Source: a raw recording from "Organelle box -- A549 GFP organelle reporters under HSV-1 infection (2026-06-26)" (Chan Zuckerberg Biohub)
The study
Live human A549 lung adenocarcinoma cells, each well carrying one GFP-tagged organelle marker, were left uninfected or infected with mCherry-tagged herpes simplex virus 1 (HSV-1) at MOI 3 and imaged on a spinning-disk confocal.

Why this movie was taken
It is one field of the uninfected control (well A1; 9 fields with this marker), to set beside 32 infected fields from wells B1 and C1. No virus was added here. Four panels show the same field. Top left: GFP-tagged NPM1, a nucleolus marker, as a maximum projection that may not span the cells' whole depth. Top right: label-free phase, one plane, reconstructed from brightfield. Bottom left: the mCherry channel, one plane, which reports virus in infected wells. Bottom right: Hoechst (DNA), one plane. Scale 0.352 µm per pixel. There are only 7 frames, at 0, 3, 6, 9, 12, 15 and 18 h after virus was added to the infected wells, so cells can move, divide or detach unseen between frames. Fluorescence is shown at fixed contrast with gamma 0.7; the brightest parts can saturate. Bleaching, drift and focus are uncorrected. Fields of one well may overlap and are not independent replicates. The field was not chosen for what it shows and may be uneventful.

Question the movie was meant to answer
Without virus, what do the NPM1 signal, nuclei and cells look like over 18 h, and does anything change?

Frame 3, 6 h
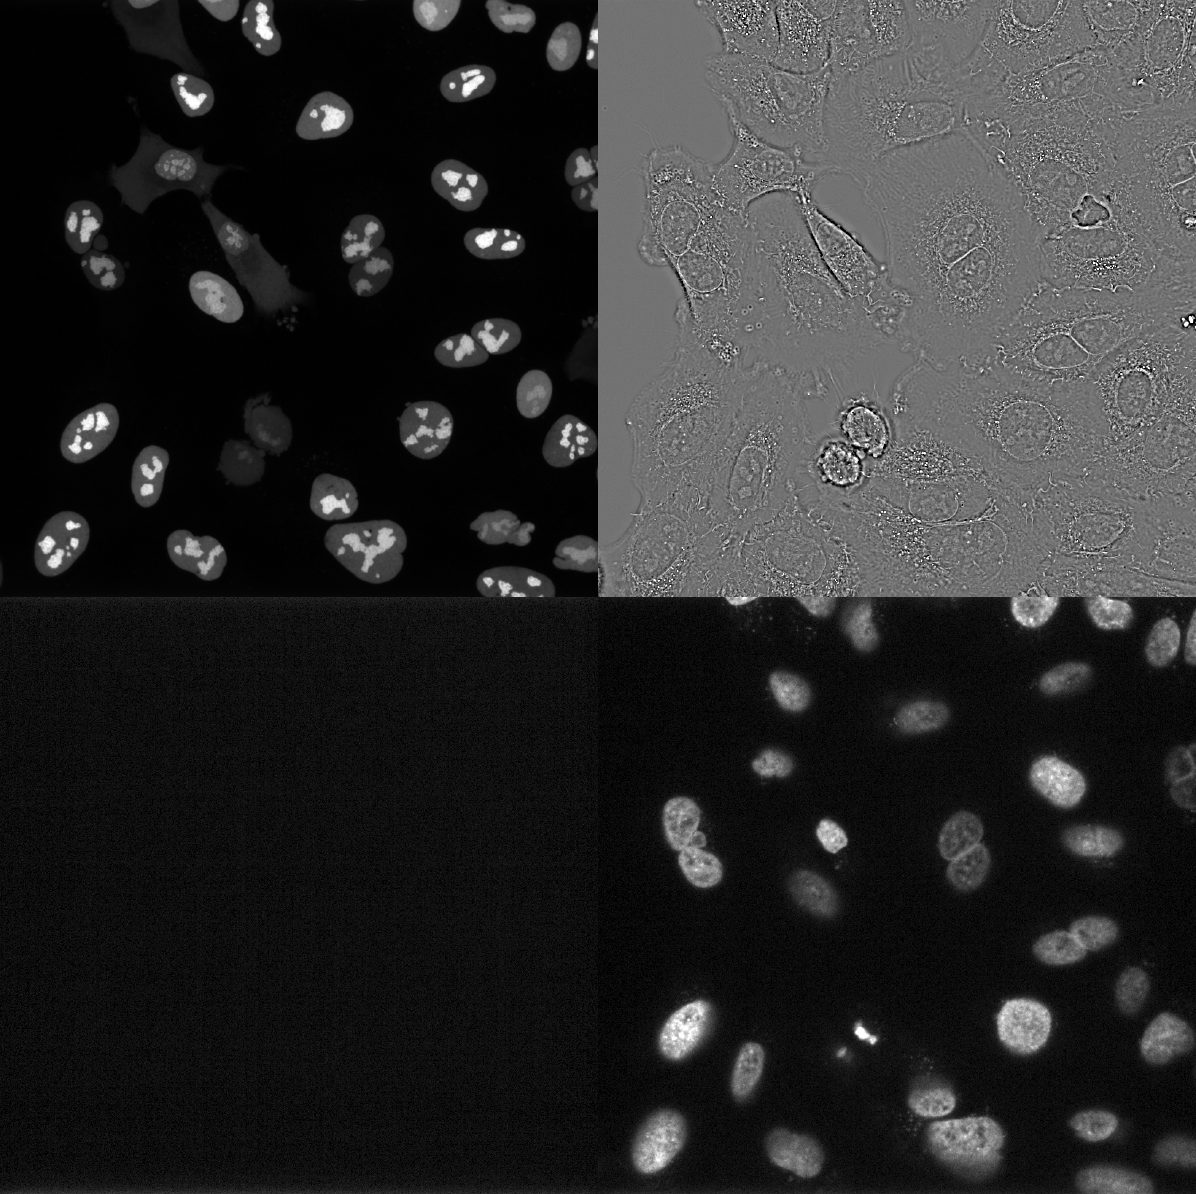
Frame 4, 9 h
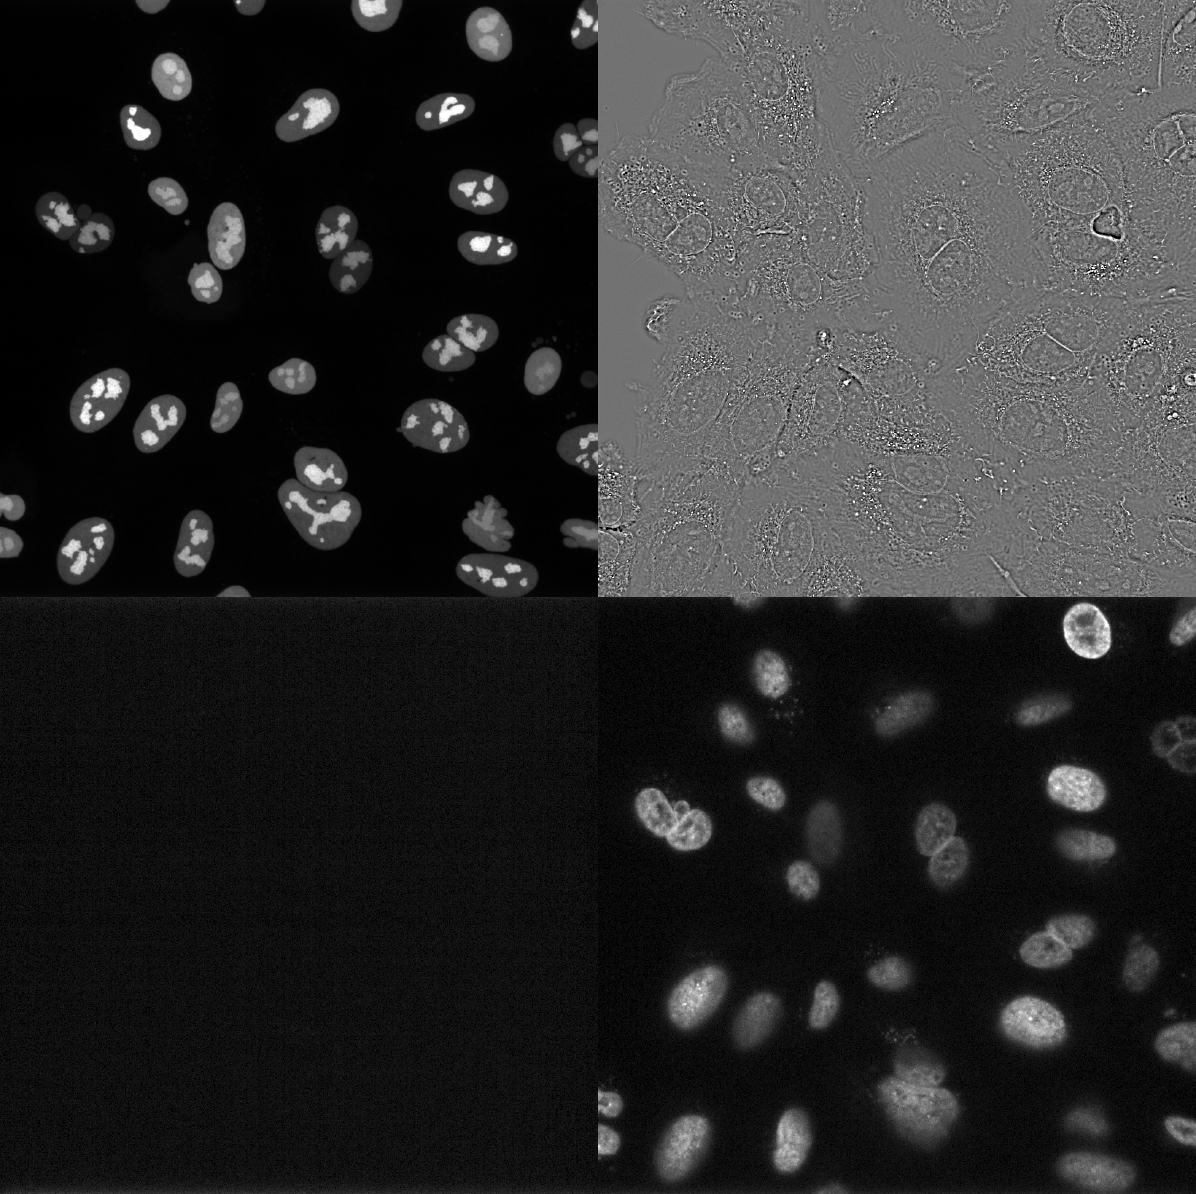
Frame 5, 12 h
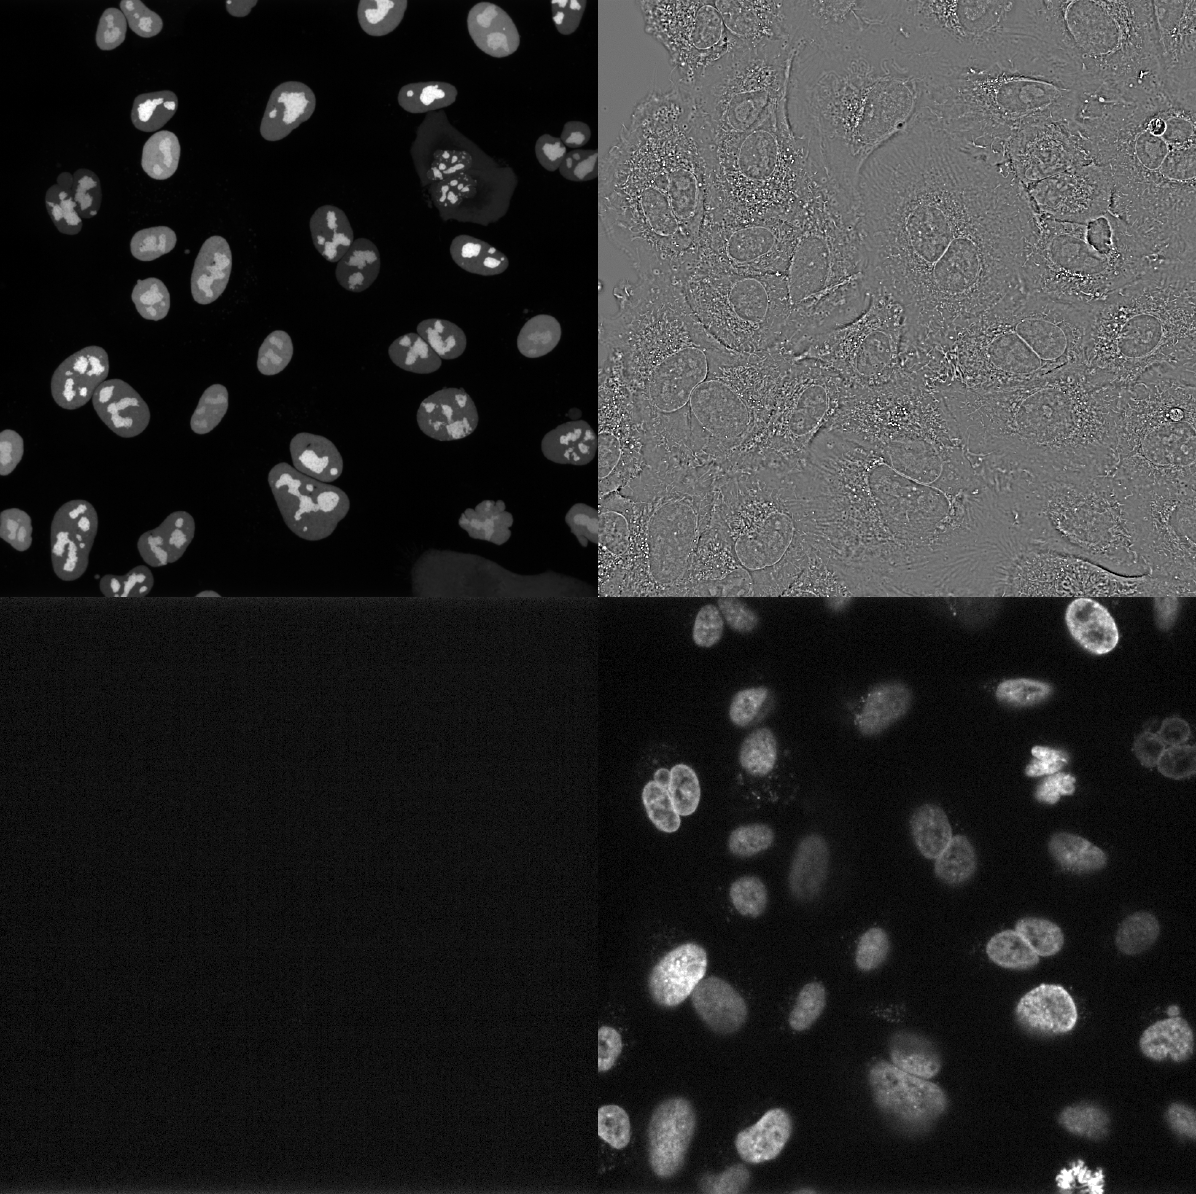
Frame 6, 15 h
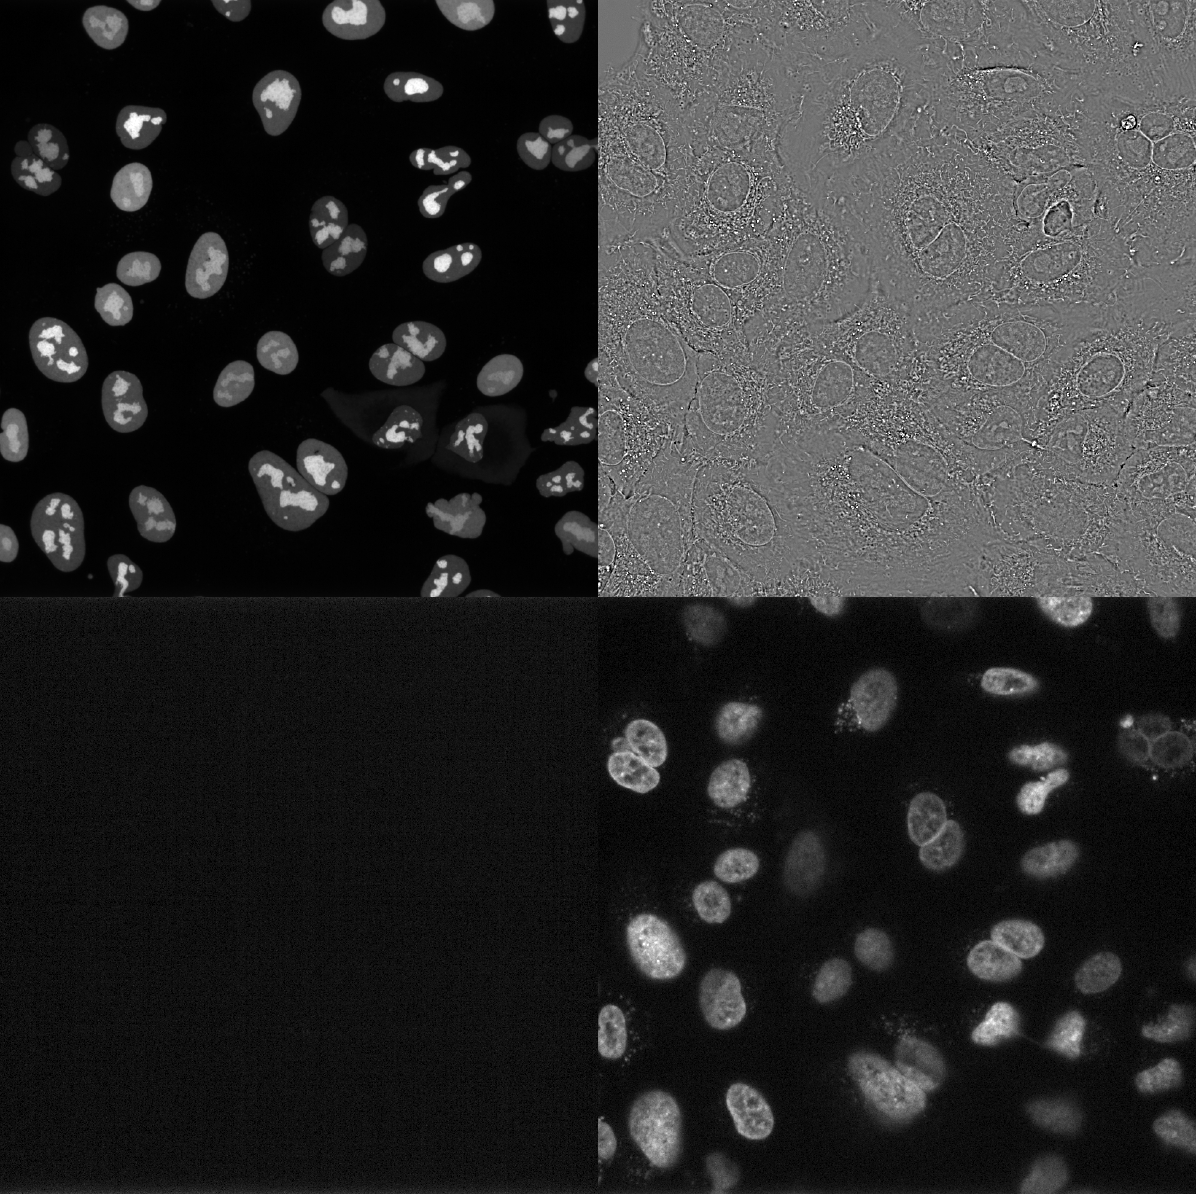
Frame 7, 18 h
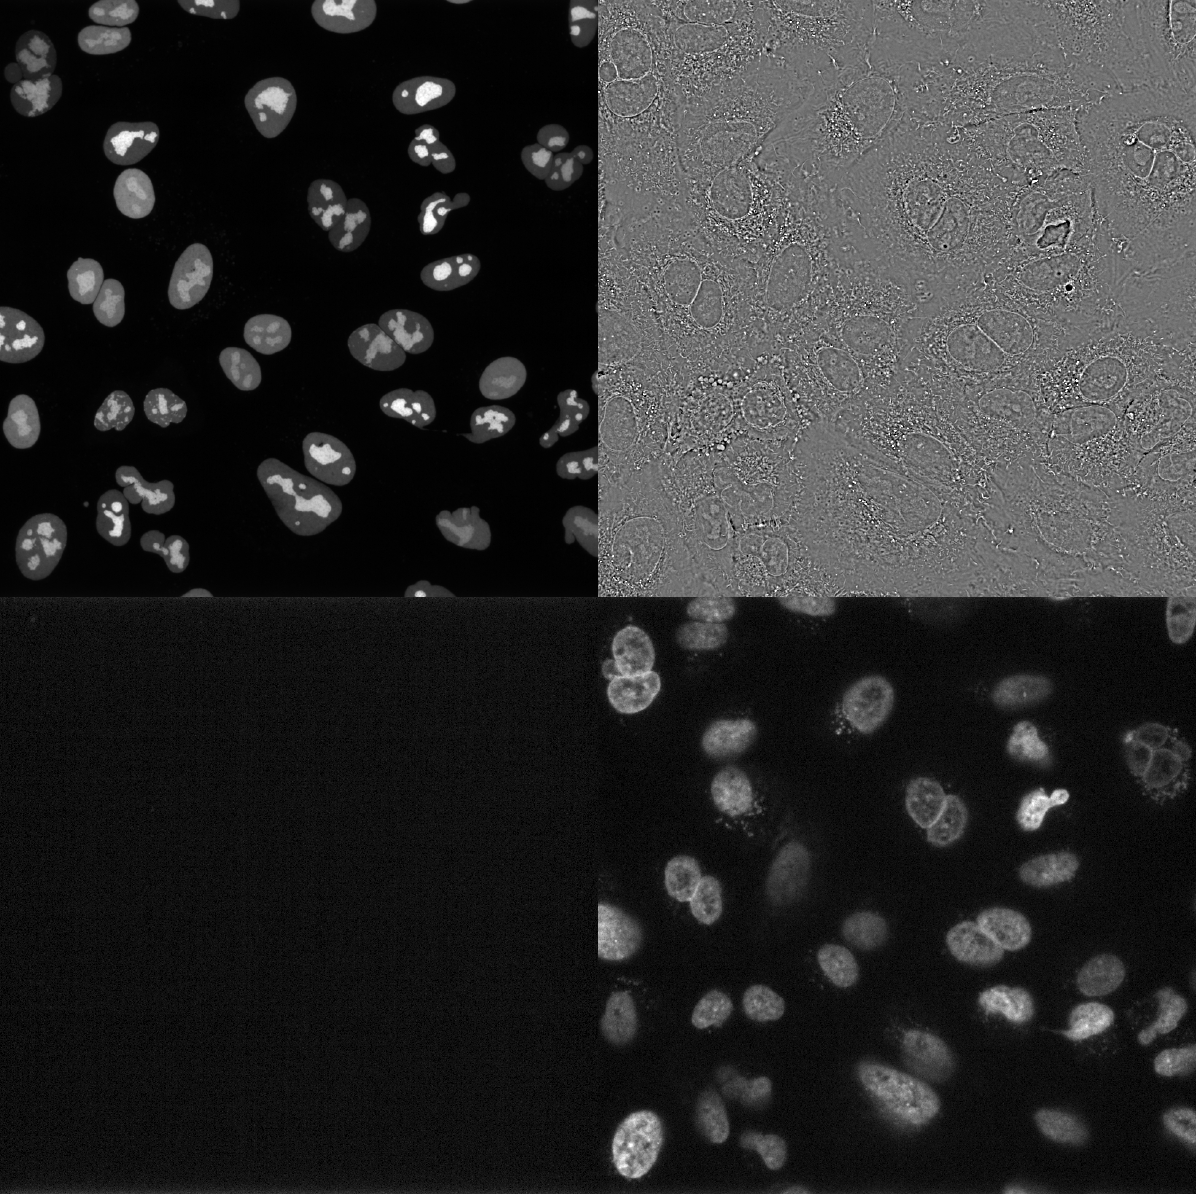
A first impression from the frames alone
A stretched chromatin bridge carries beaded NPM1 after both daughters have rebuilt nucleoli. Seen: a thin Hoechst thread joins the daughters at 15 h. At 18 h the nuclei are farther apart, taper toward each other, and an NPM1-positive beaded strand spans most of the gap. Cytoplasmic NPM1 has cleared by then, so the strand is not leftover cytoplasmic signal. Known: chromatin bridges can persist into interphase with nuclear envelope around them, and rDNA is among the last chromatin to separate. Inference: the beads could be nucleoplasm trapped in an enclosed bridge, or NPM1 on rDNA or rRNA drawn into it. The second would suggest that unresolved nucleolar chromosome arms caused the bridge.

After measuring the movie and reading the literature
Thread joining daughter nuclei carries uneven NPM1
In one pair of newly divided uninfected lung cancer cells, a thin DNA thread joined the nuclei, and three hours later patches of a nucleolar protein sat on parts of it, most likely nuclear material left inside a known kind of chromatin bridge.

One daughter pair in this uninfected field stays tied by DNA; about 13 such young pairs can be made out by eye in the four control fields, and no other shows a thread. The cause cannot be tested here: there is no rDNA, envelope or free nuclear marker.

At 12 h a large round nucleus occupies the site; at 15 h two daughters with reforming nucleoli and NPM1-rich cytoplasm have replaced it. A Hoechst thread joins them, brighter than any of 5000 random background lines. NPM1 on it does not exceed the cytosol, so nothing can be said about NPM1 on the thread at 15 h.

At 18 h the nuclei have moved from 25 to 30 um apart, the cytosol has lost its NPM1 and the nuclei taper toward each other. The strand is still detectable, though its left half is barely above its surroundings. NPM1 lies on it discontinuously: a tail from each nucleus, one faint and one clear bead, and a stretch with Hoechst but almost no NPM1. The first reader's observation is therefore correct, with the beads resting on one frame.

The clear bead reaches about 0.3 of nucleoplasmic and 0.05 of nucleolar brightness. It is near the resolution limit, so a tiny nucleolar focus is not excluded. A bright phase body on the thread might be the midbody, but it lies at the edge of the NPM1 gap and phase does not anticorrelate with NPM1 (r = +0.17), so I do not claim it causes the gap.

A bridge containing NPM1 recurs in 1 of 5 other movies, C_1_2, an infected well before clear local virus signal. Its NPM1 has no internal gap in 3 of 3 frames and sits at about 0.3-0.4 of nucleoplasm or slightly less. This shows that NPM1 can fill a bridge, but it also means that filling alone does not predict beads.

Persistent, unevenly stretched interphase bridges with abnormal envelope are known (PMC7347108), as are nuclei distorted toward a bridge (PMC12528419). rDNA is trapped at the furrow under topoisomerase II inhibition, but not seen in bridges in unperturbed anaphase (PMC6683752). Nucleoplasm in an enclosed bridge is the most economical reading for this pair (about 70%); NPM1 on rDNA remains possible (about 15%), as does an already broken bridge (about 11%). Maximum projection could overlay NPM1 from another height, and single-plane Hoechst could hide DNA. It is a sound observation and a new case of a known kind.

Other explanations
1. NPM1 on rDNA or rRNA drawn into the bridge, possibly with acrocentric arms causing it: about 15%. For: focal NPM1 beside DNA-positive, NPM1-free strand; NPM1/DNA about twice nucleoplasmic; the other bridge in C_1_2 is not beaded; PMC6683752 shows rDNA trapped in the furrow under topoisomerase II inhibition. Against: dim bead; the same paper sees no rDNA or UBF bridges in unperturbed anaphase. rDNA FISH not possible here.
2. Bridge already snapped, beads being fragments or retracted ends: about 11%. For: left-half Hoechst barely above its flank; NPM1 discontinuous. Against: Hoechst remains raised across the NPM1 gap.
3. Leftover cytoplasmic NPM1 or NPM1 held by a midbody remnant: about 2%. Against: cytosol at background; NPM1 low at the phase body.
4. Chance debris, bleed-through or misregistration: about 2%. Against: checks.
A contributing cause, untested: Hoechst plus light (PMC10509460 concerns SiR-Hoechst); no dye-free control.

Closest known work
Nearest: PMC7347108 (opened passages): DNA-stainable bridges persist many hours into interphase, stretch non-uniformly with taut and slack segments, and have aberrant envelope and defective nucleoplasm. Same: persistent, stretched, uneven bridge. Differs: induced bridges, GFP-BAF, no NPM1 in the passages read. What is left as new: only that NPM1 marks one such bridge unevenly in 1 uninfected A549 pair.
PMC12528419 (opened passages): cytokinesis bridges, nuclei under tension and distorted toward the bridge. Same: tapered nuclei. Differs: no NPM1 in the passages read.
PMC6683752 (opened passages): rDNA linkages resolve in unperturbed anaphase; topoisomerase II inhibition traps rDNA in the furrow. Differs: drug-treated RPE1, GFP-UBF/FISH.
PMC8160109 (opened passages): review of bridge fates.
PMC10509460 (opened passages): SiR-Hoechst and light cause bridges.
PMC11446916 (opened with term search, no match): emerin and bridge resolution.
PMC10131833 (abstract only): ANKLE1 at midbody processes bridges.

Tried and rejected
Noise: rejected by random-line nulls. Chance debris: unlikely. Channel offset: rejected. NPM1 enrichment on the thread at 15 h: not found. Midbody squeezing as the cause of the NPM1 gap: not supported along the strand (r = +0.17), and no gap in C_1_2 (0 of 3 frames).

Projection: the NPM1 panel is a maximum projection, which can place NPM1 from another height on the thread in x-y but cannot create a gap, except that its depth may not cover the whole cell. Hoechst is one plane, so tilt could fade the left half and distort NPM1/DNA ratios. Frames are 3 h apart; beads rest on one frame. Gamma was undone with an unknown black point.

Ridge search over 6 movies gave 188 candidates, mostly nuclear rims, cell edges and perinuclear specks; it recovered both main frames and C_1_2 at 3 h but missed C_1_2 at 6 and 9 h, so absence elsewhere also rests on viewing. My first straight trace of C_1_2 at 9 h missed the curved bridge and was replaced by a ridge-following trace. The C_1_2 bridge is out of the Hoechst plane over much of its length at 6 h. Automated pair counting was contaminated by glare. Maciejowski 2015 could not be opened. No paper describing NPM1 beads on such a bridge turned up in the searches run.

